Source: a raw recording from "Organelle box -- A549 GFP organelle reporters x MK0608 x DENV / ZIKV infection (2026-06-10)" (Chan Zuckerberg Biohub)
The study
Live human A549 lung adenocarcinoma cells carry one GFP organelle marker and one mCherry virus reporter. Wells are uninfected or infected with the virus matching the reporter, and receive MK-0608, an inhibitor of viral genome replication, or DMSO (vehicle).

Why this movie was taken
It is one of 16 fields of Zika virus infection with 30 µM MK-0608; fields of one well may overlap and are not independent replicates. Nobody chose it for what it shows. Top left: GFP-TOMM20 (mitochondrial outer membrane), maximum projection that may not span the whole cell depth. Top right: label-free phase, one plane. Bottom left: mCherry pAL17, a ZIKV translocation sensor; from general knowledge, such sensors are anchored in the endoplasmic reticulum and move into the nucleus once cut by the viral protease. Bottom right: merge, GFP green, mCherry magenta. Four frames at 0, 6, 12 and 18 h after the first, which was a few hours after virus addition; dose not given. 0.352 µm per pixel. Fluorescence has gamma 0.7 and fixed contrast; bright parts can saturate. Bleaching, drift and focus are uncorrected, and cells may move, divide or detach between frames.

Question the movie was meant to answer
In cells given Zika virus and MK-0608, what happens, if anything, to the sensor's location, the mitochondria and the cells over 18 h?

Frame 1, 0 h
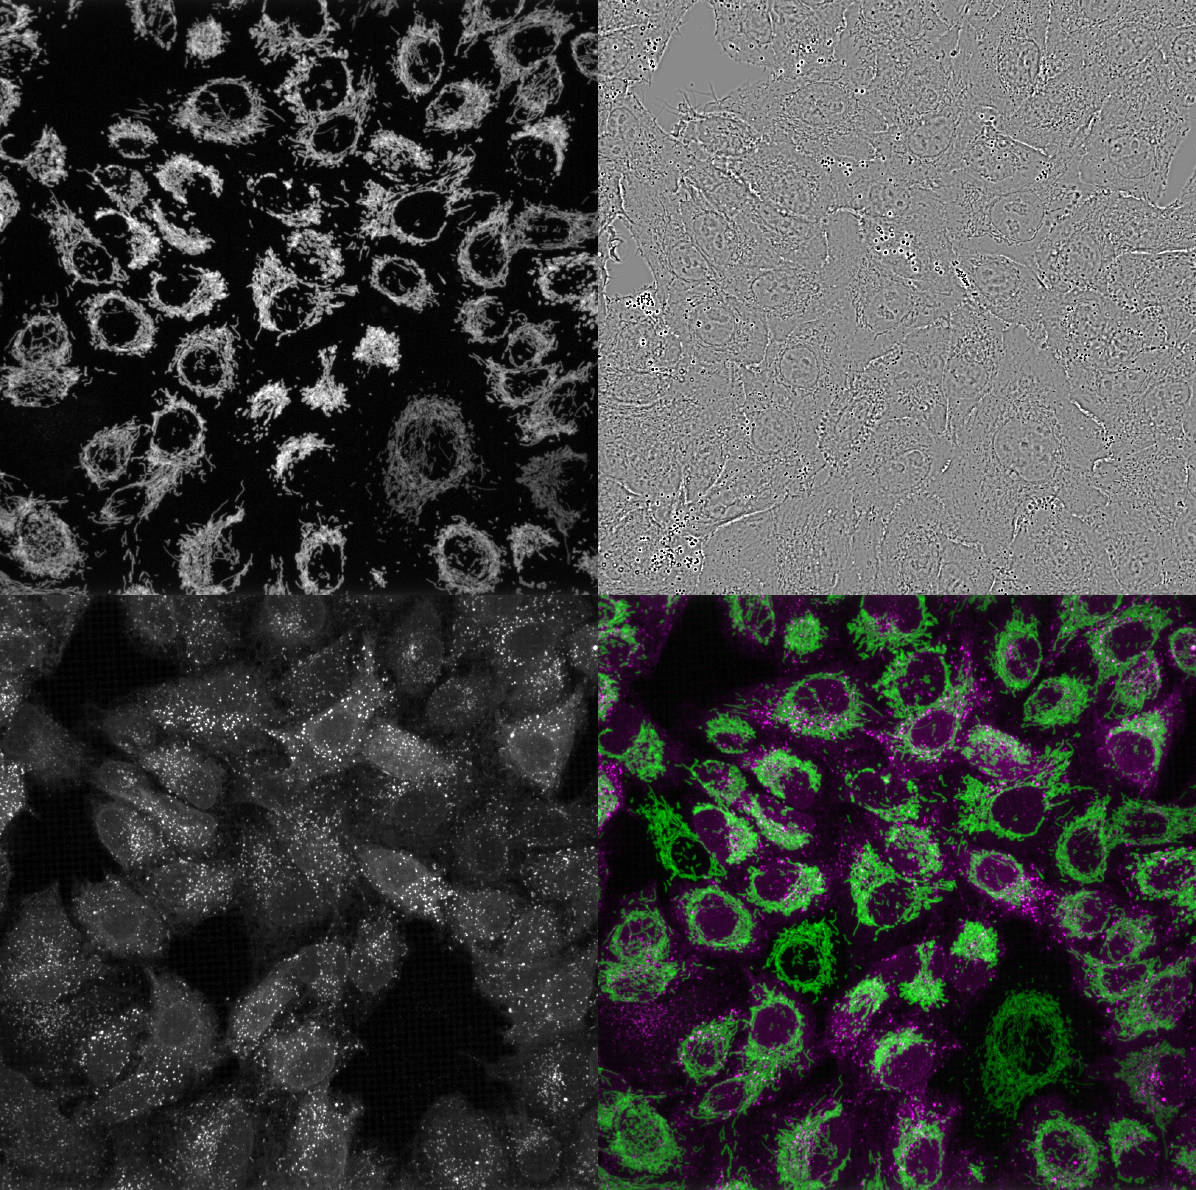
These A549 lung carcinoma cells are the host for Zika virus, whose RNA genome is translated at the endoplasmic reticulum (ER) into a polyprotein that the viral NS2B-NS3 protease helps cut. The pAL17 sensor should report that protease by releasing mCherry from the ER into the nucleus. MK-0608, a nucleoside analogue, blocks the viral polymerase. Incoming genomes can still be translated, but few new ones should follow, so the test is whether protease activity stays too low to move the sensor and whether mitochondria and cells stay intact.

A few hours after virus addition, the cells form a spread, nearly confluent layer, with nucleoli visible in phase and no widespread rounding. TOMM20 outlines mostly filamentous mitochondria packed around nuclei, with shorter pieces in some cells; flaviviruses can remodel this network, but nothing here marks infection. The sensor gives a diffuse signal plus many cytoplasmic puncta, probably mCherry accumulated in lysosomes, though ER aggregates are possible. Some nuclei match or slightly exceed their cytoplasm, so weak nuclear signal is a baseline, perhaps from uncleaved leakage or out-of-focus light, and only a clear rise would suggest cleavage. A few cells, including a large one with dim TOMM20, show almost no sensor and cannot report infection.

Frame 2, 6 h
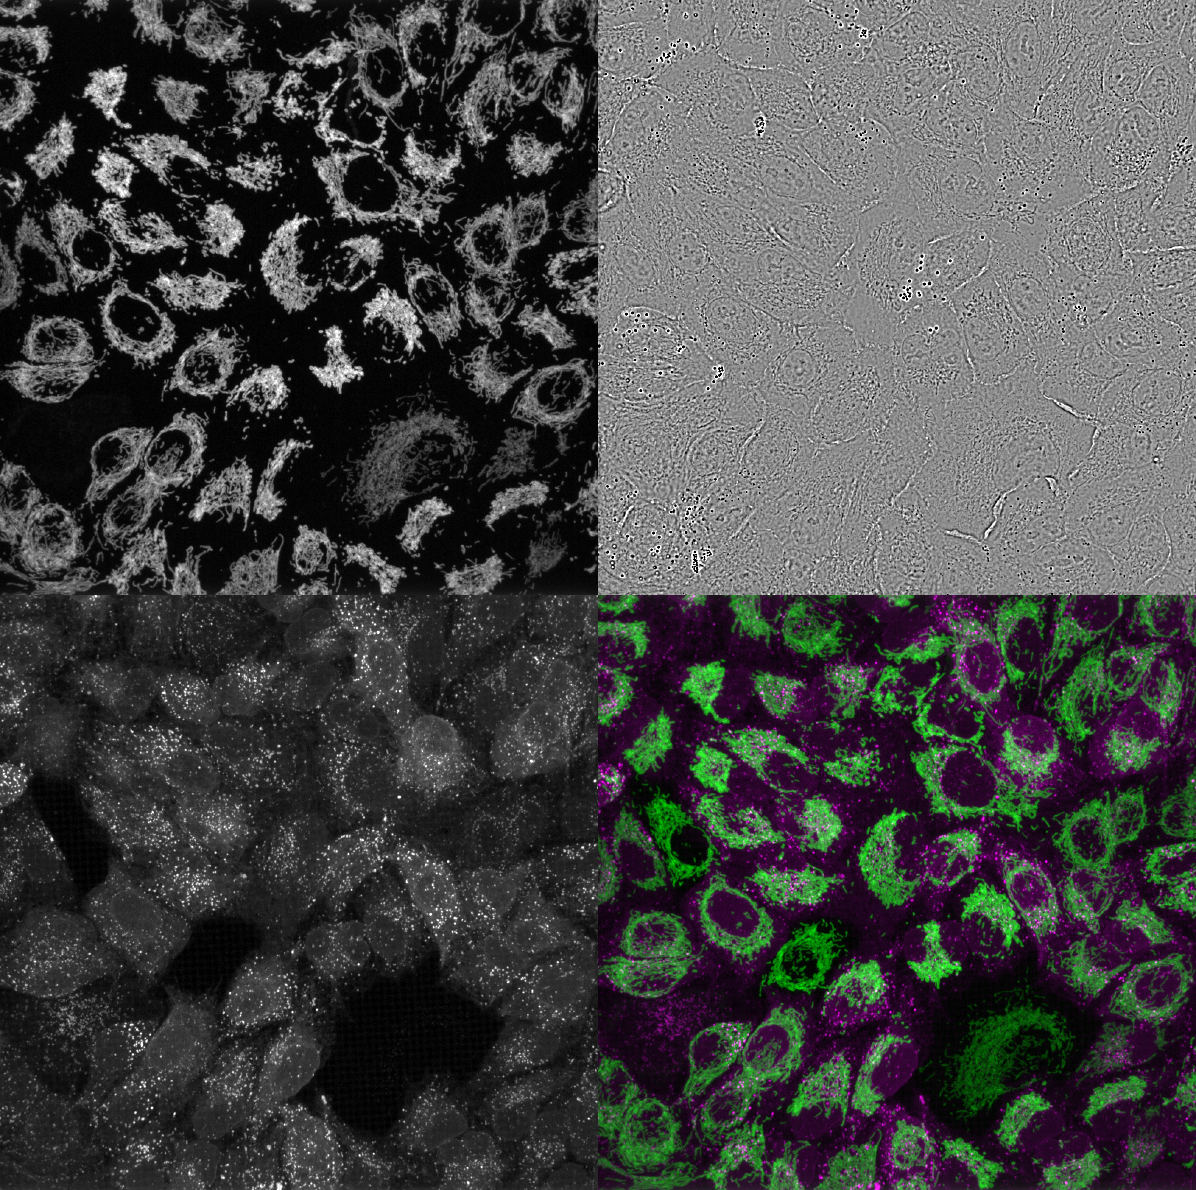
The sensor stays mostly uncleaved, or cleaved too little to detect: mCherry remains diffuse and punctate in the cytoplasm, and the typical nucleus is still dimmer than its own mitochondria-rich cytoplasm, at about 0.8 times, as at the start. One cell above the centre is bright throughout. Its nucleus, a round region capped by mitochondria, is slightly dimmer than the cytoplasm beside it and edged by a brighter rim, so this is a high-expressing or thick cell with intact sensor rather than early cleavage. This fits MK-0608 limiting new genomes and hence protease, but it may simply be too early for translocation, or few cells may be infected. In an infected field given vehicle instead, a few nuclei are already brighter than their cytoplasm by this time, which favours a delay by the drug.

The cells are active, spreading and moving until the bare gaps seen in phase are closed, with no widespread rounding. More cells now hold their mitochondria as a compact cap or crescent on one side of the nucleus, and the large sensor-poor cell goes from a ring to a lopsided network with scattered short pieces. Motor-driven repositioning along microtubules during migration and crowding probably explains much of this, since uninfected cells form the same caps. Filaments persist, so there is no general mitochondrial collapse.

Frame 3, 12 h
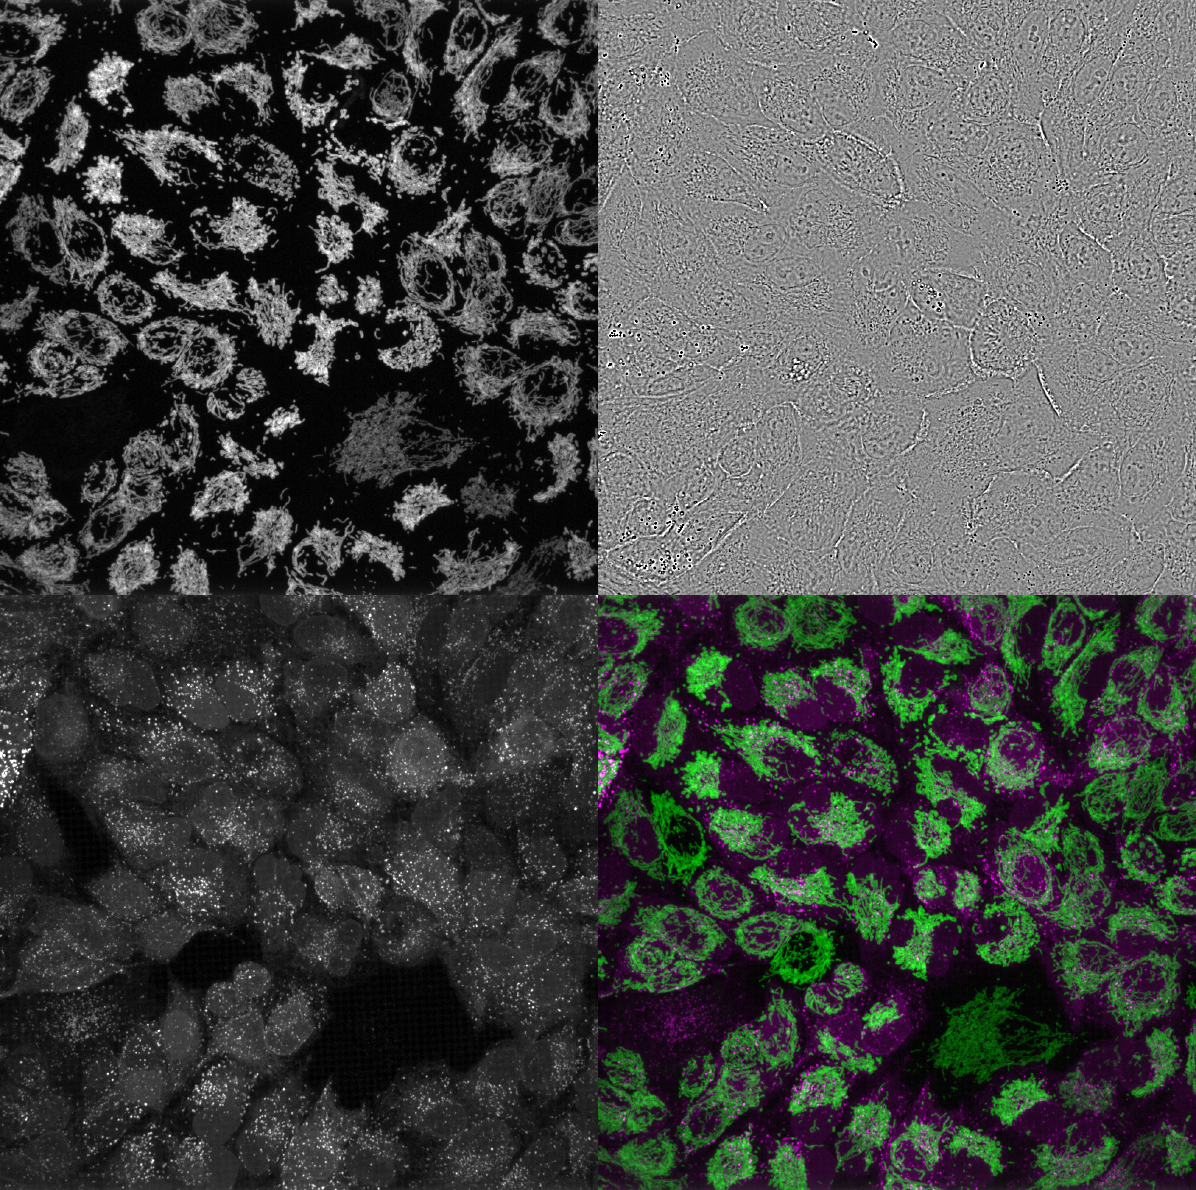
Cleaved sensor now probably begins to collect in a few nuclei. In two neighbouring cells low in the layer, left of the large sensor-poor cell, smooth oval nuclei have become about 1.5 and 1.7 times as bright in mCherry as their cytoplasm, a contrast they did not have before. Most other cells still show no clear cleavage: their sensor is cytoplasmic and punctate, and their nuclei are smooth discs that barely match their surroundings. The bright cell above the centre is not among the converts, since its nucleus, now largely ringed by mitochondria, is no brighter than its cytoplasm. In an infected field given vehicle, most nuclei already glow at this time, so MK-0608 has probably held back genome supply and protease here, although a difference in infection between wells could contribute.

The layer looks more crowded and has probably gained cells by division: near the centre, two small, matching mitochondrial clusters sit side by side like new daughters, though no mitosis was caught. Most cells keep filaments, but a few, including a bright-edged cell beside that pair, hold short, separated mitochondria. Recent division, stress, drug or infection could cause this, and the two converting cells still keep many filaments. The large sensor-poor cell now extends long filaments to one side, so its network is rearranging rather than collapsing.

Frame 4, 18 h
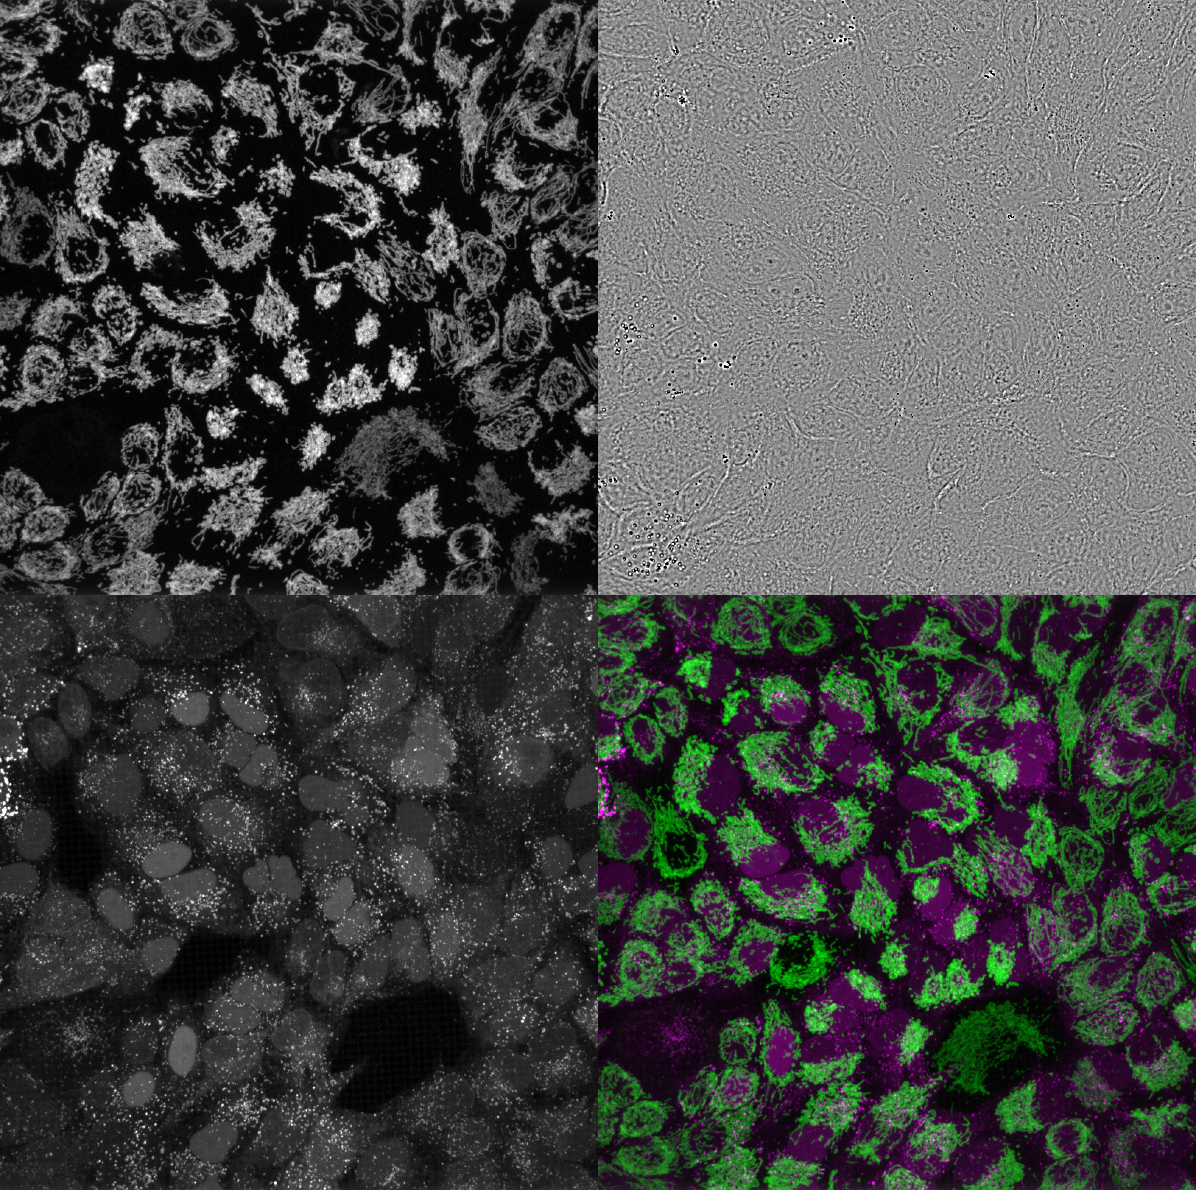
The sensor now moves into the nucleus in many cells. Roughly two-thirds of about forty nuclei measured are brighter in mCherry, relative to their own cytoplasm, than any nucleus measured in uninfected fields with or without MK-0608, and about ten are at least twice as bright as their cytoplasm. The two early converts have risen to about four times. Near the last position of the bright cell above the centre, two or three smooth nuclei lie pressed together beside their mitochondria, so it too may have converted. Cytoplasm around the brightest nuclei has darkened while total reporter signal hardly changed, so existing mCherry has relocated, as expected from NS2B-NS3 cleavage. Many cells toward the right edge keep dim nuclei and are uninfected or too early. Infected cells given vehicle reached brighter nuclei by 12 h, so MK-0608 probably delays and weakens protease build-up without stopping it. Translation of incoming genomes, residual replication or both could supply that protease.

Mitochondria do not collapse in step with this signal. The brightest convert now has short rods around its nucleus where it earlier had long filaments, yet its partner keeps a filamentous ring. More central cells hold mitochondria in small, compact clusters beside the nucleus, and uninfected cells do this too, so crowding or recent division is enough to explain it. The layer remains closely packed, without the rounded and disintegrating cells seen by now in the infected, vehicle-treated field.

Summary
Zika genomes are translated at the ER, and the viral protease helps cut the polyprotein. Cutting of the pAL17 sensor should free mCherry to enter nuclei, while MK-0608 should limit new genomes and so the protease supply. At 0 h, A549 cells form a nearly confluent layer with largely filamentous mitochondria, punctate cytoplasmic sensor and nuclei mostly dimmer than their cytoplasm. At 6 h the sensor has not changed; one bright cell near the centre is bright throughout, not in its nucleus. At 12 h two neighbouring nuclei low in the layer rise to about 1.5 and 1.7 times their cytoplasm. By 18 h these reach about four times, and roughly two-thirds of about forty nuclei measured exceed the uninfected range, so most of the shift falls between 12 and 18 h. Meanwhile cells close the bare gaps and crowd together, probably with some division, and many gather mitochondria into caps or compact clusters. Filaments persist, and widespread rounding or loss is not seen.

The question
The sensor does move to the nucleus despite 30 µM MK-0608, but late. Two cells show it at 12 h and many at 18 h, and other fields of the same well show it at 18 h too. Uninfected fields, with drug or vehicle, show no comparable nuclei through 18 h, so the signal needs infection. An infected field given vehicle has some bright nuclei at 6 h and most by 12 h, with some rounded, disintegrating cells by 18 h. The drug therefore probably delays and weakens protease build-up. In Vero cells, 11 µM of the same compound almost completely blocked Zika antigen (PMC4862633), so the escape here may reflect cell type, virus dose, timing or translation of incoming genomes. Mitochondria reposition and sometimes shorten without general collapse. With one well per condition compared and unknown dose, the size of the delay and the number of infected cells remain uncertain. Replicate wells, viral RNA measurements and tracked nuclear-to-cytoplasmic ratios would settle them, because six-hour gaps leave cell identity uncertain.

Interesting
1. Converting nuclei often neighbour each other: the first two at 12 h are adjacent, and the probable daughter pair seen at 12 h corresponds to two bright, abutting nuclei at 18 h. Siblings may inherit infection or cleaved sensor, or infection may be local. Confidence is low to moderate. Frequent imaging with lineage tracking, then staining for NS3 and double-stranded RNA, would test this.

2. Compact mitochondrial caps become common, even in the large sensor-poor cell, but uninfected fields with drug or vehicle show them too. They therefore need neither infection nor MK-0608, and crowding is the likeliest cause. A slower drug effect is still possible, since 2′-C-methyl nucleotides inhibit mitochondrial RNA polymerase in vitro (PMC3499576). Density-matched wells with mitochondrial transcript and respiration measurements would test that.

3. A large cell at the lower left has sensor but almost no TOMM20, and its puncta form a central cluster from the start that tightens only slightly, with median spread about 10 µm at 0 h and 9 µm at 18 h. These may be lysosomes near the centrosome. Confidence is moderate for the cluster and low for its tightening and identity. LAMP1 and centrosome labelling, with and without microtubule disruption, would test it.

